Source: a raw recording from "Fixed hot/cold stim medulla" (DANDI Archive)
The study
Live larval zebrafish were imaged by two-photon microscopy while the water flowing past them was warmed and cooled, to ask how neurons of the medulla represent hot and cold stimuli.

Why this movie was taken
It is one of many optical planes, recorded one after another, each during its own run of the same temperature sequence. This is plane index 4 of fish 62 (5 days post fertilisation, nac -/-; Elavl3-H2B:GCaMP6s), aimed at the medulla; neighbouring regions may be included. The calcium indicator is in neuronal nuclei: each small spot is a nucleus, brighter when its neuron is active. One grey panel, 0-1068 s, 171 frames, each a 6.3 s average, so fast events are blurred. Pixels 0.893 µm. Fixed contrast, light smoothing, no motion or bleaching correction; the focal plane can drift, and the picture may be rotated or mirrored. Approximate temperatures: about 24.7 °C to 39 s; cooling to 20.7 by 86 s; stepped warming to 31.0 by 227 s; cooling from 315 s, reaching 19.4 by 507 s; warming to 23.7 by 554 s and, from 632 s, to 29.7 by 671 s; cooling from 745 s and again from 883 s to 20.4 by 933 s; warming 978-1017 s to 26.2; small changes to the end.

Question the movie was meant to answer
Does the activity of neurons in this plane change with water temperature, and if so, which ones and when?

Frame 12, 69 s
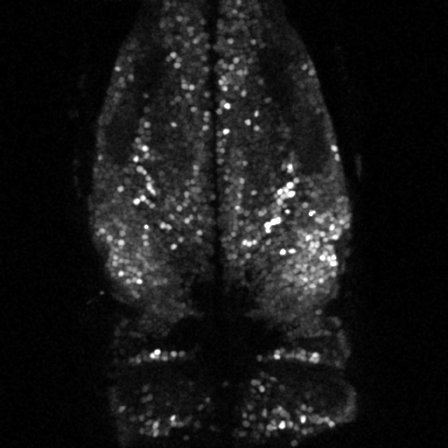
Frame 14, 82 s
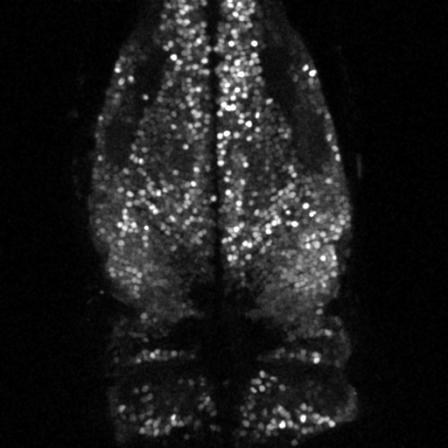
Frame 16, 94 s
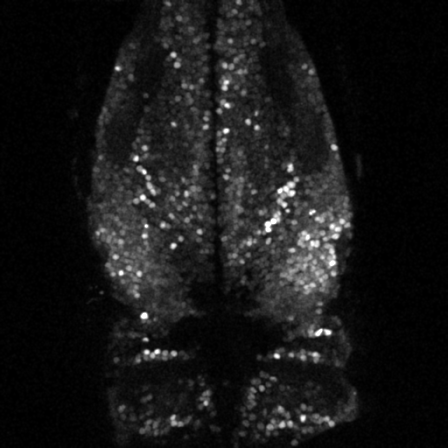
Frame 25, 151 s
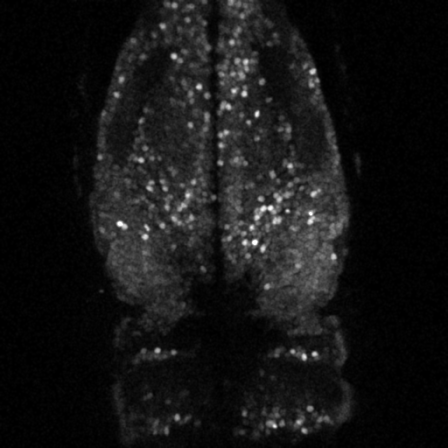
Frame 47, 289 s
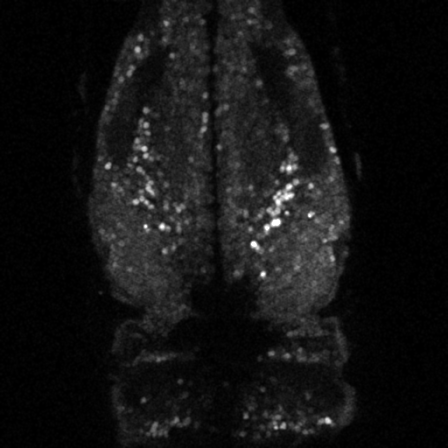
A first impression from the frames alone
Medial midbrain nuclei peak as fast cooling ends and fade in steady or still-falling cold, a rate-like response. Seen: the same nuclei rise smoothly in all four coolings. They peak at about 88, 421 and 823 s, as fast cooling stops, at very different temperatures (near 21, 21 and 25.8 °C). Between 433 and 471 s they lose about half their brightness while the water keeps getting colder. They stay dark through the depth jumps at 559 and 616 s, so tilt does not produce the signal. Inference: they follow rate of cooling, or they adapt to cold within tens of seconds. The fourth peak (about 967 s, some 30 s after fast cooling) does not fit a pure rate code.

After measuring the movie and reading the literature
Midline cells light up in cooling, then fade
In one optical plane of one baby zebrafish, a small two-sided group of about a dozen cells beside the brain's midline brightened on average in four of four large water coolings and faded once fast cooling ended or the water warmed again; whether temperature alone or also the fish's movement drives this is untested.

First, what could not be tested: there is no tail recording here, no ramp of different speed to one end temperature, no model of movement combined with cooling rate, and no second plane with these nuclei. The cause is inferred from four coolings in one fish.

What is seen: about a dozen nuclei beside the midline, in front of the cerebellum and presumably in midbrain, are nearly dark in warm water. Their mean peaks in 4 of 4 large coolings, near 87, 420, 822 and 967 s, and not in a fifth cooling of 1.1 C. After the longest cooling it loses about two thirds of its brightness from 433 to 471 s while the water still cools slightly. Single nuclei are less regular: 1 of 12 does not follow, others skip or weaken in a cooling, at least two brighten again near 480 s.

Could processing have made this? It is one plane with no projection, and the run is nearly complete. Averaging to 6.3 s blurs peak times and hides swim bouts, but cannot create rises lasting a minute. The display gamma was inverted before measurement. Neighbouring nuclei fall far less than the group, and jumps at 559 and 616 s do not light it.

What it may mean: a filter comparing present temperature with a running average of about 40 s predicts held-out coolings (CV 0.83) better than rate (0.54-0.59) or cold level (0.28). Per nucleus, the squared form beats rate in 9 of 11 and level in 11 of 11. But the filter had far more settings to choose from, its time constant is loose (20-80 s), and it places the fourth peak 25 s early. Adaptation within tens of seconds is favoured; a smoothed rate response is close to it and not refuted.

Movement is the main rival. Three of four peaks follow a strong image disturbance within about 20 s. Disturbances outside cooling give no comparable response, and motion alone predicts nothing, but movement gating a cooling signal is open.

The response form is common. It fits 77 of 414 ROIs in this plane, though 90 sustained cold ROIs exist beside 83 transient ones and the wider transient class partly coincides with disturbed frames. It recurs in 4 of 5 other movies; plane 17 is unusable.

The nearest paper opened, PMC10310322, cites rate-of-change neurons and reports receptive fields for slow cooling in larval zebrafish. The record links no paper. What is left as possibly new is the position of this group and its response to large water coolings.

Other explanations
1. Movement or a cooling-driven behavioural state, alone or gating a cold signal: about 0.2. For: 3 of 4 peaks follow within about 20 s of a strong image disturbance (81, 791-816, 948 s), and a smaller dip at 402 s precedes the other. Against: the disturbances outside cooling or cold at 150-163, 559 and 615 s, and one at 527 s during warming, give no comparable response; motion alone CV -0.13, motion x cold 0.10; adding motion to the filter gives no gain (0.82). Movement x cooling rate was not tested, so gating stays open.

2. Pure rate without adaptation: about 0.1. CV 0.54-0.59; during a nominally constant ramp the signal keeps growing.

3. Absolute cold as sole cause: about 0.03. CV 0.28; fades in falling cold.

4. Focus, tilt or bleaching: below 0.02 as the main cause; neighbours and the 559/616 s jumps argue against it.

5. Late fourth peak: planes 12 and 18 of fish 62 also have a late maximum or hump at 961 s, fish 88 and 95 do not peak then. In planes 12 and 18 the 961 s frame also has a lower image correlation (0.75 and 0.80), so fish-62 movement as well as its temperature course could explain it. Undecided.

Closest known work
Nearest: PMC10310322 (opened), eLife 2023. Same: larval zebrafish, nuclear GCaMP6s, two-photon. It cites Haesemeyer 2018 for neurons computing rate of temperature change, and reports a receptive-field cluster for cooling over slow timescales (cluster 4, enriched in forebrain) and one for colder temperature (cluster 12, hind- and midbrain); it suspects timescales beyond its 10 s window. Differs: random laser heat, no long water coolings to 19 C; no such medial group in the passages read. Left as new: at most the position of this group and its response to large water coolings.

PMC12151342 (opened): zebrafish thermal behaviour and modelled mixed-selectivity neurons (temperature with movement), relevant to the movement rival; no cold adaptation in the passages read.

PMC10641456 (opened): fly larva cool cells respond more to steeper cooling; different animal and cell level.

PMC13171105 (opened): mouse cold-selective spinal projection neurons; related in kind only.

PMC12393609 (opened): not relevant to cold responses in the passages read.

PMC6078824: a guess at Haesemeyer 2018, not in the open collection, not read.

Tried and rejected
Models rejected: level, rate, level + rate, rate x cold, motion, motion x cold; adaptation + motion gave no gain.

'This group is special' rejected: the same form fits 77 of 414 ROIs in this plane (shift null mean 1.0, max 5) and 64-134 in the four usable other movies (null max 2-6).

'Transient cells dominate' rejected for this plane: 83 transient (below half at 470-500 s) against 90 sustained (80% or more). Transient exceeds sustained in the four usable others: 114/43, 55/25, 204/23, 88/13; thresholds are arbitrary.

Also against: this plane's wider transient class peaks at 910 and 948 s, in the frames with the lowest correlation (0.54, 0.57), and near 797-804 s, also disturbed. Part of that wider class is movement-linked in activity or in focus.

Corrected from my first version: 5 of 5 movies is now 4 of 5, and 'all four coolings' now refers to the group mean.

